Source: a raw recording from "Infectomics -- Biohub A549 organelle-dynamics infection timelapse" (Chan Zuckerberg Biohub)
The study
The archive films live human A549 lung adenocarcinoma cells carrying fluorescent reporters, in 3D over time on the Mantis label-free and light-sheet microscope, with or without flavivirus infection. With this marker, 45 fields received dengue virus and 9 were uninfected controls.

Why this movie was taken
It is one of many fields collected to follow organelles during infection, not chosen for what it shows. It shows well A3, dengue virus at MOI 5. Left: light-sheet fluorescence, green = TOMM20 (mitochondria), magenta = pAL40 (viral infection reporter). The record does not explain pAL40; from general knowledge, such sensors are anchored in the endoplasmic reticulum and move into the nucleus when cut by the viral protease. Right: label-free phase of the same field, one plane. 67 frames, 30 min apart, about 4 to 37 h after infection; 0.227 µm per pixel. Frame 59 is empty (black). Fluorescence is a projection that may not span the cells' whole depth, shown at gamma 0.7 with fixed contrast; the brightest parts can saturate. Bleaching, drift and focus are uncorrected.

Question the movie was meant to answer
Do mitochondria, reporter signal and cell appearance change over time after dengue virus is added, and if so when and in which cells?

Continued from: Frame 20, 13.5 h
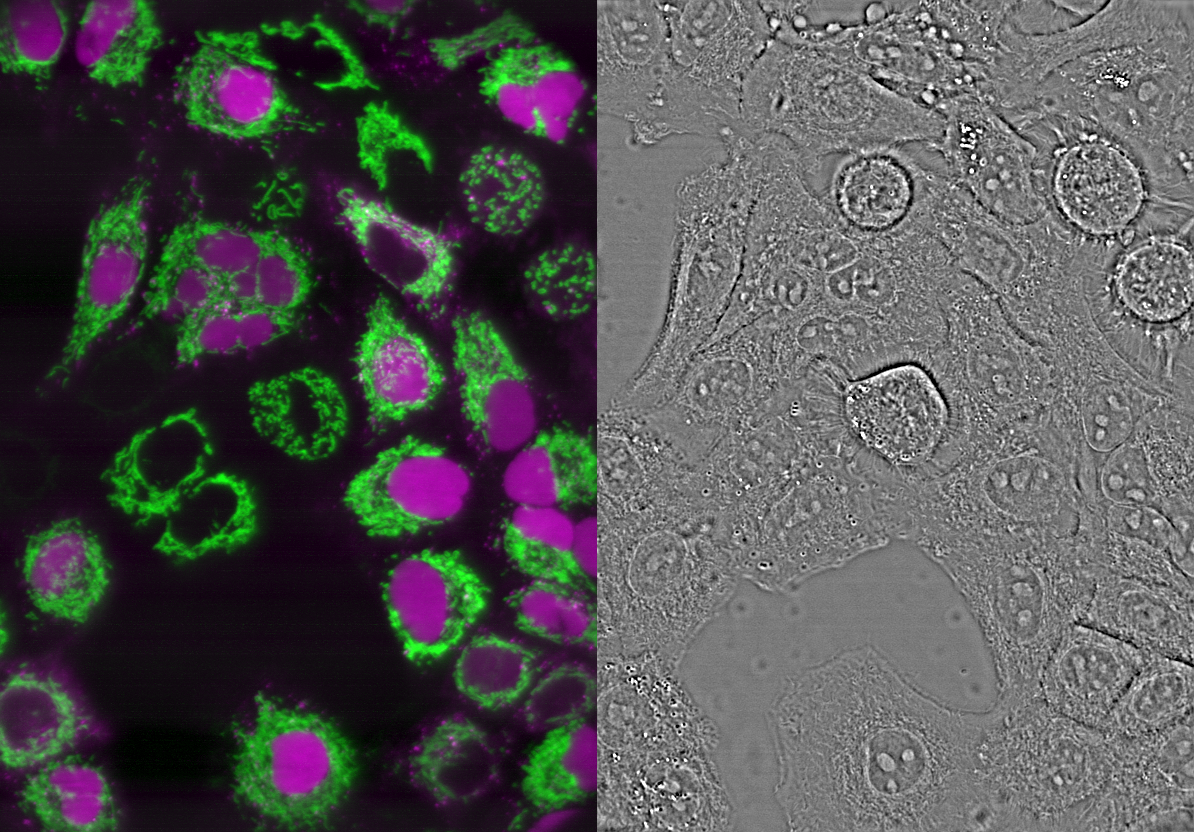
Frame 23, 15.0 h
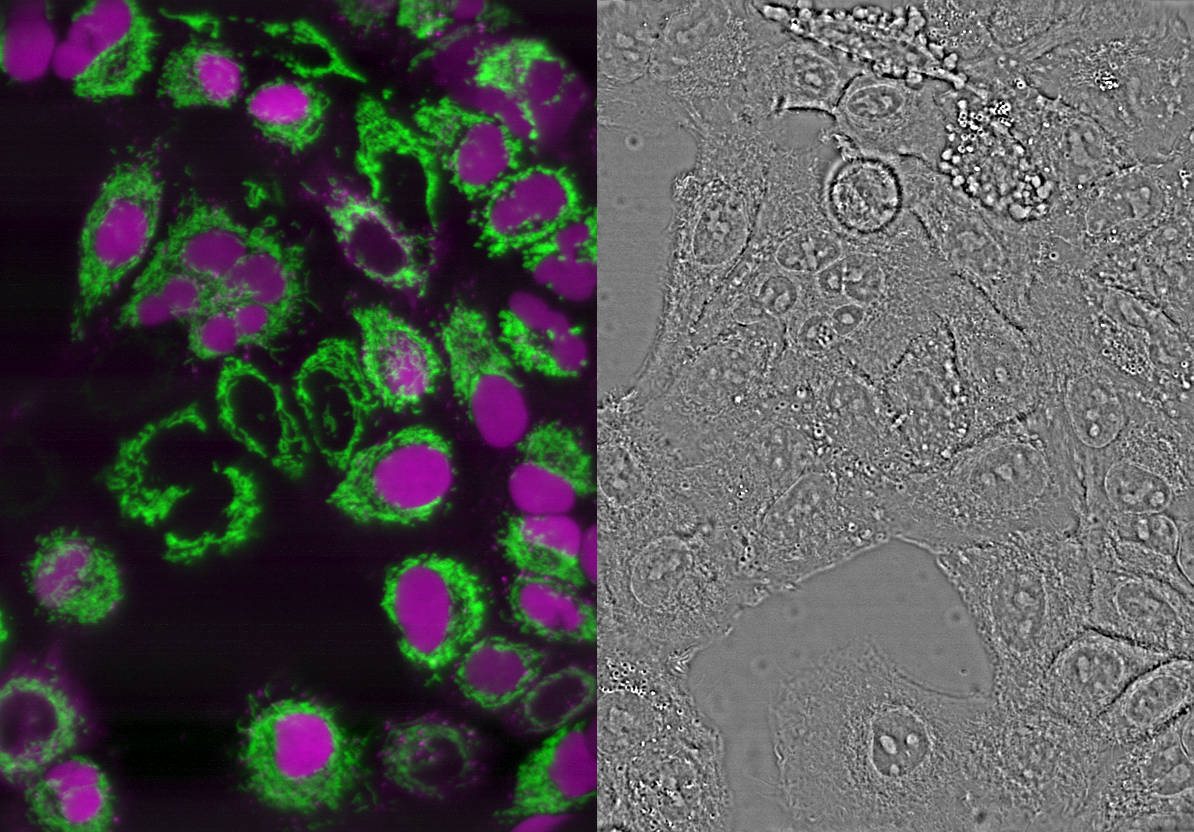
Nuclear pAL40 returns after division, supporting the idea that mitosis only disperses the cleaved sensor while dengue protease remains probably active. The two switched cells that had rounded each give way to two flattening daughters by 14 h, with pAL40 back in their nuclei, as expected once re-formed envelopes resume import. The uppermost cell repeats the sequence: at 14 h it rounds, its mitochondria fragment and pAL40 spreads through it; by 14.5 h there are two small cells, and their nuclear signal strengthens by 15 h.

The undivided flat cell also divides by 14 h. Its daughters bleb briefly, then flatten as short mitochondria lengthen into perinuclear networks, so the mitotic fragmentation is reversible.

The blebbing partner has stayed round since 13 h, perhaps delayed in mitosis, while both of the other bleb-former's daughters bleb strongly again. At the upper right, the many-lobed bright nucleus probably ruptures at 15 h: its pAL40 falls to about half and floods the whole cytoplasm within one frame. The cell stays flat and its mitochondria stay clustered rather than scattering, which fits a torn envelope better than mitosis.

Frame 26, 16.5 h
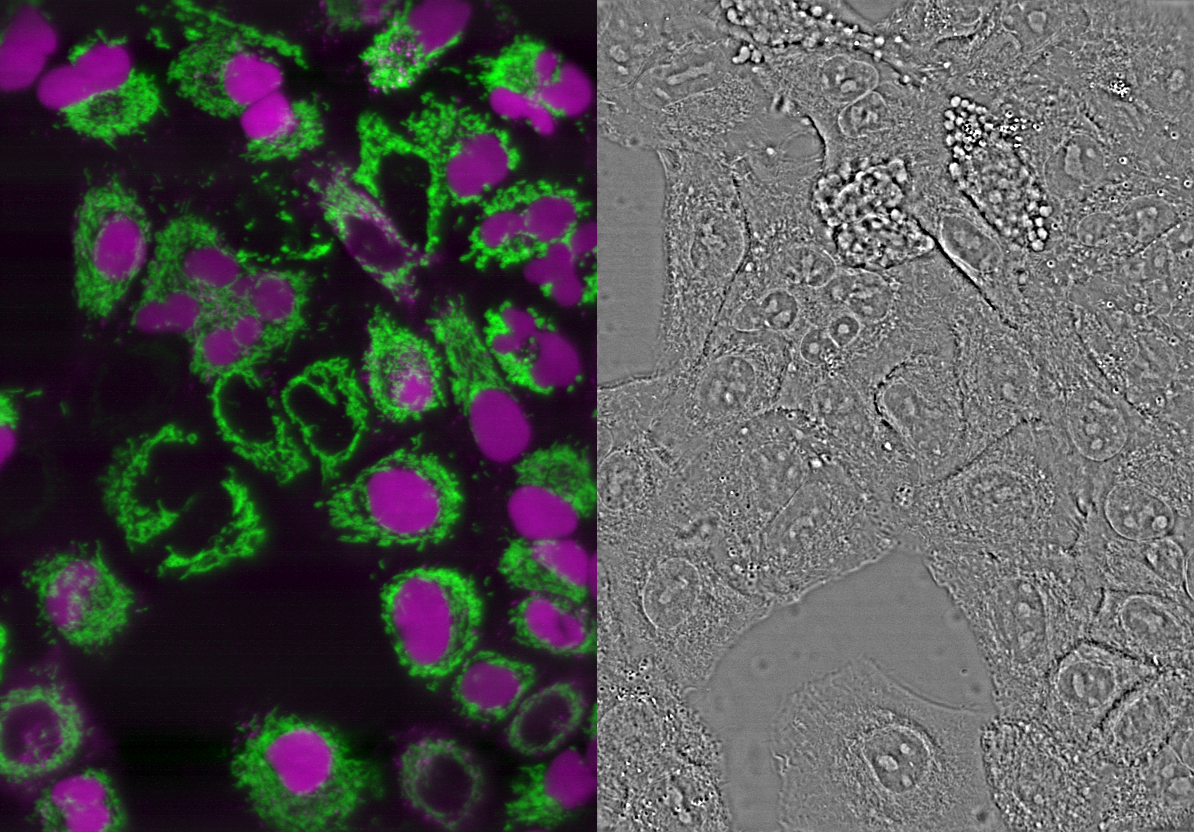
The blebbing partner probably leaves mitosis after 2 to 2.5 h of rounding. Its smooth surface erupts into blebs by 15.5 h, as when cortical contractility is reactivated at anaphase, and the mass looks briefly two-lobed. By 16 h its short mitochondria seem to outline two clear areas, possibly nuclei, inside one blebbing mass, so tight daughters or failed cytokinesis are both possible.

At the upper right, pAL40 is back in the several nuclear lobes by 15.5 h and has left the cytoplasm. The cell never rounded, so rupture followed by resealing and re-import explains this better than mitosis. In other work dengue protease cuts nuclear pore proteins (PMC7354628), but a lobed nucleus may simply be fragile. The uppermost cell's daughters gain nuclear signal as they draw together, while the multinucleate cell stays modest. Mitochondria in switched cells remain mostly threadlike, although those of the large upper-right cell's daughters are short rods.

A dim cell at the lower right draws in its mitochondria and gains a pebbly surface by 16 h, probably from new blebbing. Its nucleus still excludes pAL40, so the reporter gives no sign of dengue protease there, whereas the central puncta-bearing cell's nucleus stays filled.

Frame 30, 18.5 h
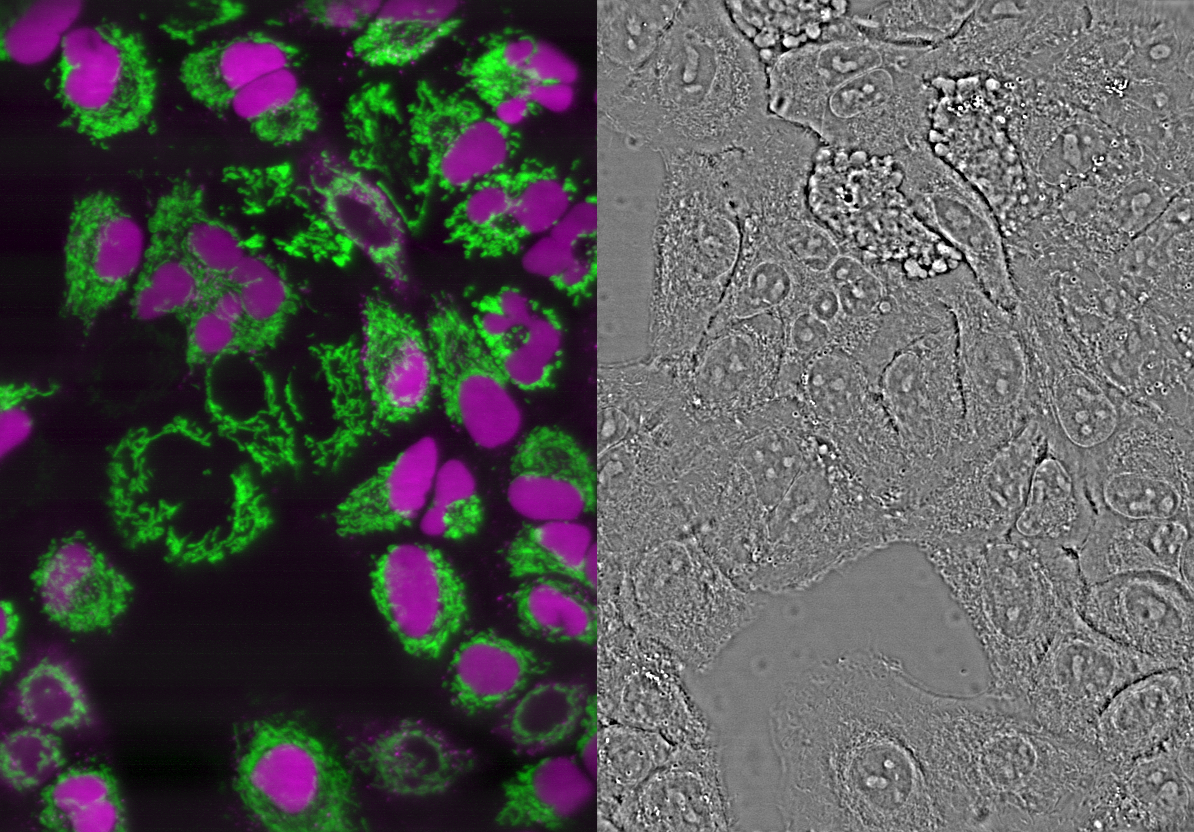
Division itself does not send pAL40 into the nucleus, which strengthens the case that dengue protease does. Two cells divide in parallel. The switched cell above the gap rounds at 17 h with chromosomes lined up in a plate, its mitochondria in short scattered pieces and pAL40 dispersed. By 17.5 h it has given two daughters with bright nuclei, and these spread with threadlike mitochondria by 18.5 h. A cell at the lower left, whose pAL40 is mostly cytoplasmic, also rounds at 17 h and divides by 17.5 h, but both daughters still exclude the sensor from their nuclei.

The central puncta-bearing cell stays switched: its nucleus remains filled while the puncta thin out and shift to one side, as expected if uncleaved sensor is no longer piling up in the cytoplasm, although bleaching could also dim puncta. The multinucleate cell's nuclei strengthen slightly.

The pebbly cell at the lower right flattens into the gap, so its contraction was reversible. The two central blebbing cells persist, their mitochondria gathering into thicker clumps in the left one.

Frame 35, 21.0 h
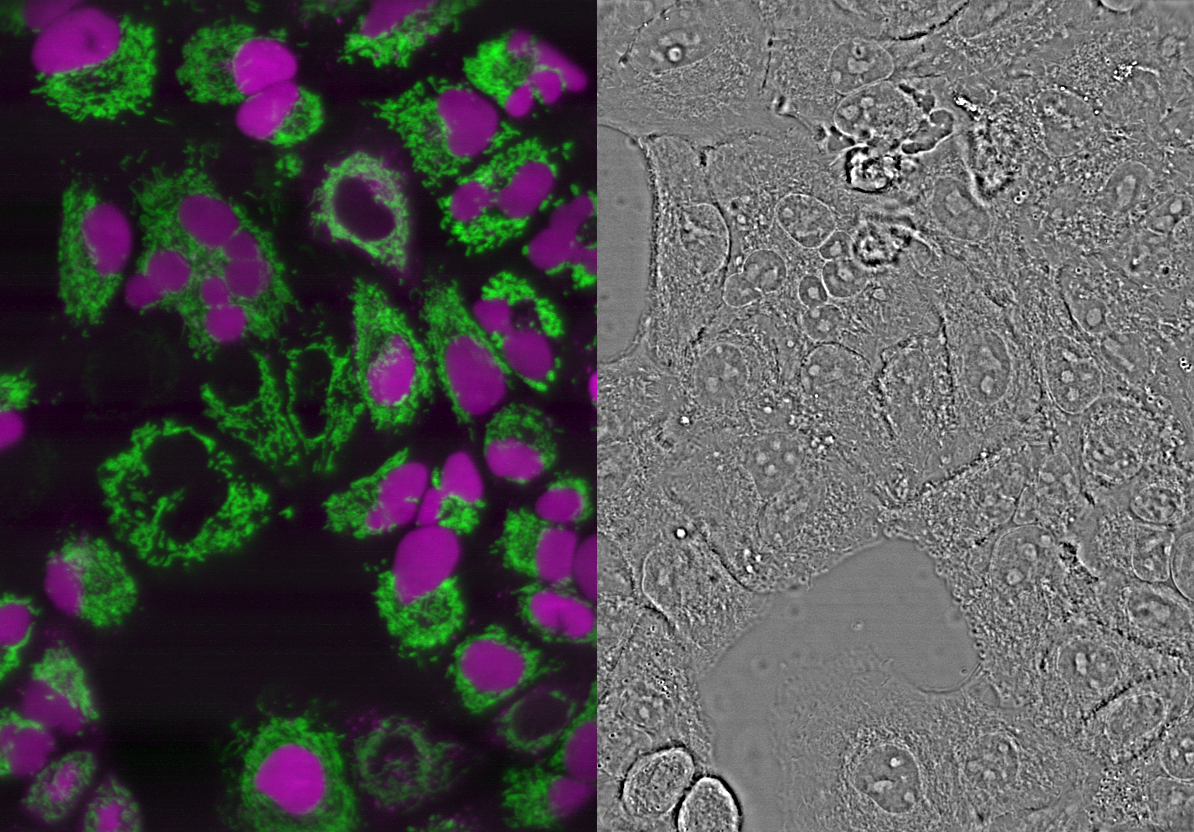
The two central blebbing cells are probably dying or detaching. They shrink from about 20 h, and by 21 h only dark, lobed remnants lie over their neighbours, while their TOMM20 almost vanishes from the imaged depth. Lifting out of that depth could account for part of this loss. My earlier argument against apoptosis covered their long viable phase, not this end; because they lack pAL40, infection cannot be shown as the cause. The slender cell wedged between them, whose nucleus was notched at 7.5 h, broadens as they go, with mitochondria still networked and pAL40 still excluded from its nucleus.

Protease activity is probably spreading. The lower-left daughters that excluded pAL40 after dividing have filled nuclei by about 19.5 h, so switching followed division by about two hours. Switched cells still divide: one at the right edge rounds at 20 h with pAL40 dispersed and yields two daughters by 20.5 h, their nuclear signal stronger by 21 h. Another at the lower left divides by 21 h.

In the switched spindle-shaped cell beside the gap, mitochondria shift from a ring to one side of the nucleus without obvious fragmentation, perhaps through migration or ER remodelling.

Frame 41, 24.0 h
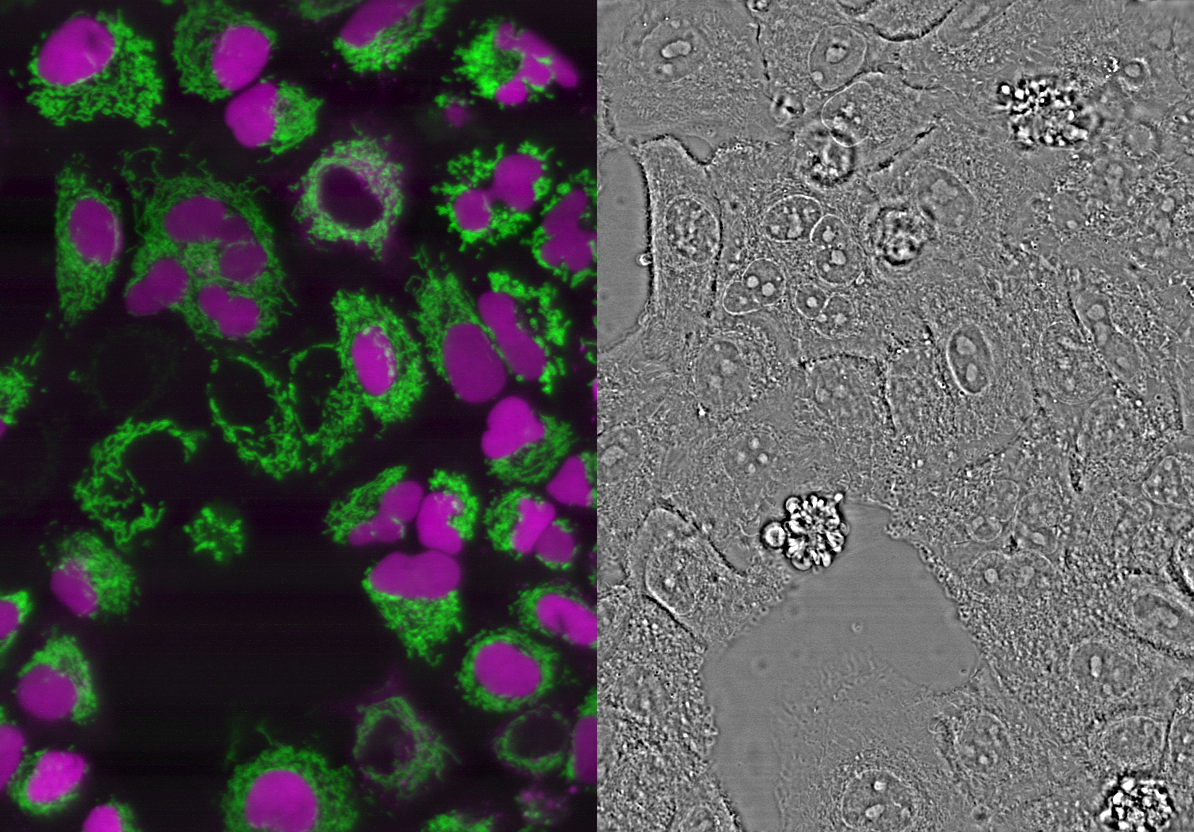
Cell death has probably now reached cells with dengue protease activity, although reporter-poor cells die too. The first is at the lower-right edge: its nucleus is intact at 22 h, pAL40 floods the blebbing cell at 22.5 h, and by 23 h only shrunken pAL40-bearing bodies and little TOMM20 are left. At the upper right, another switched cell keeps both signals until 23.5 h; by 24 h a strongly blebbing mass lies there and both are almost gone. Such sudden contraction fits apoptosis. But one flat pAL40-poor cell also collapses by 24 h, its mitochondria shrinking into a small clump, so infection cannot be assigned as the common cause. The two earlier bleb-formers remain compact, TOMM20-poor bodies, supporting death.

Switched cells still divide: one at the right rounds at 23 h, and both daughters regain nuclear pAL40 by 24 h. Some bright nuclei become notched beside one-sided mitochondria, perhaps pressed by remodelled ER. In the upper-right cell with two nuclear lobes, mitochondria are short, thick rods without mitotic rounding. They have looked short since it divided at 13.5 to 14 h, so this may be a lasting trait of its lineage rather than a new effect of infection. The multinucleate cell keeps threads.

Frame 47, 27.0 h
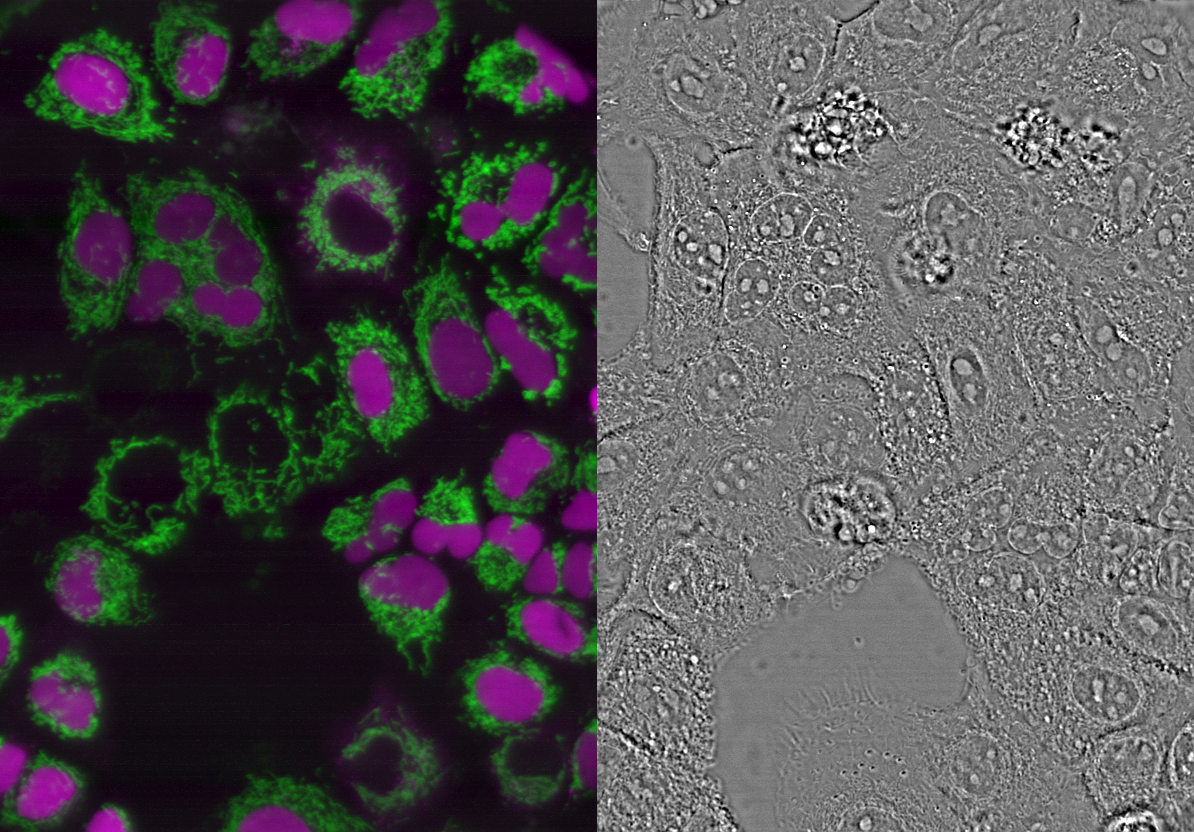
A third cell with probable dengue protease activity has now died abruptly. The switched cell near the top with one-sided mitochondria keeps both signals through 25.5 h; by 26 h it is a blebbing mass with only faint scattered TOMM20 and pAL40. This matches the deaths at the lower right and upper right before 24 h and fits apoptosis, but reporter-poor deaths still leave infection unproven as the cause. The collapsed flat cell's TOMM20 clump fades by about 26 h, its body loses its crisp blebs, and neighbours spread into the space beneath it.

In surviving switched cells at the right, short, thick mitochondria ring clearings beside bent or lobed nuclei. Expanded ER harbouring replication membranes could occupy these clearings and press on nuclei, though ER is unlabelled here; ER expansion alongside sensor switching has been reported in other cells (PMC9640912). The short form persists without mitotic rounding, but it was present many hours earlier in at least one of these cells, so it may be infection-linked or simply that cell's habit. It is not universal: the multinucleate cell keeps threads and modest nuclear pAL40. The broad cell beside the earlier bleb-formers still excludes the sensor, so it may be uninfected or slow to switch.

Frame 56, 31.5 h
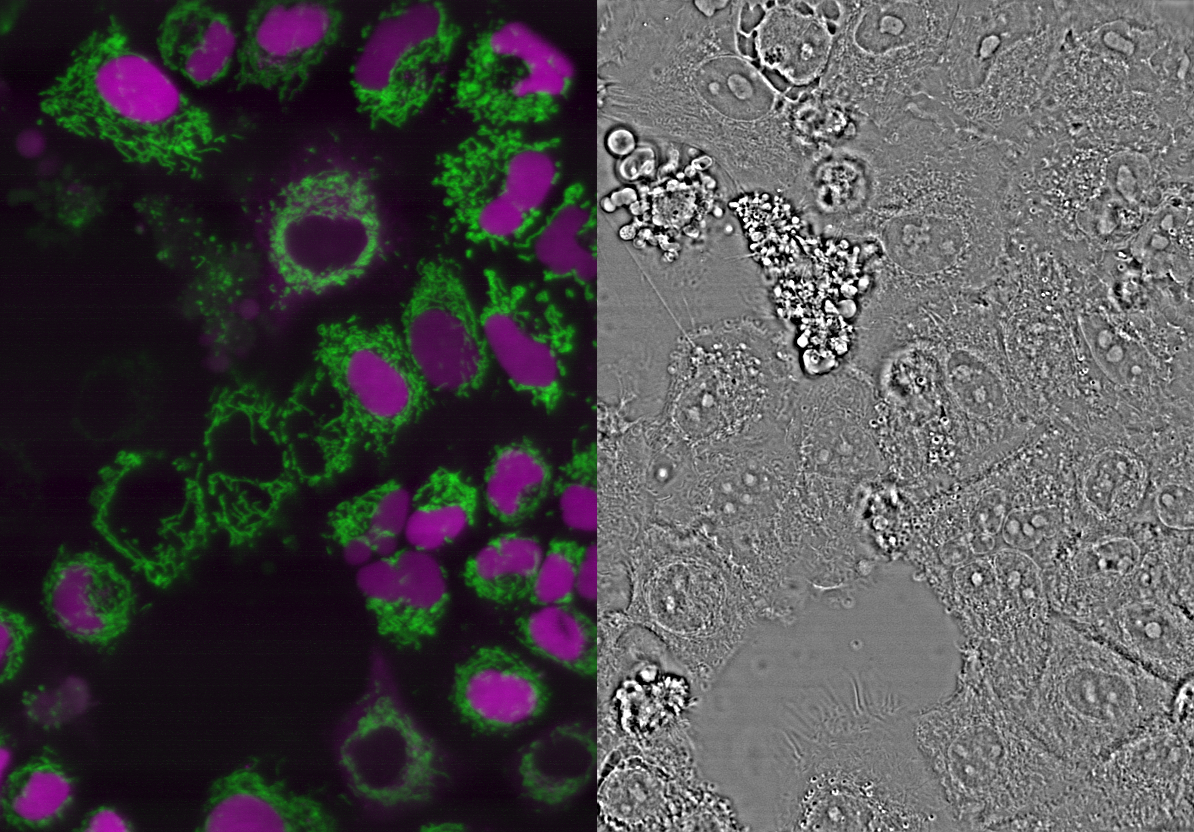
Death is now spreading through the cells with probable dengue protease activity. The multinucleate cell keeps fine mitochondrial threads and modest nuclear pAL40 through 29.5 h. By 30 h it is a blebbing mass with small pAL40-bearing bodies, and by 31 h only scattered remnants are left. A switched cell at the lower left collapses by 30.5 h, and the multinucleate cell's switched neighbour, still intact at 30.5 h, is a blebbing, dim mass by 31 h. The speed fits apoptosis, and the multinucleate cell shows that mitochondrial shortening need not precede death.

That neighbour developed a border of vacuole-like spaces by 28 h, three hours before collapse. Swollen ER or endosomes, or fluid at loosening contacts, could produce them. Two switched cells at the top show similar spaces; one loses them by 31 h, so the spaces can resolve without immediate death.

The pAL40-poor cells with long mitochondria survive, as does the broad cell that still excludes the sensor. This cluster of deaths strengthens the link to infection without proving it.

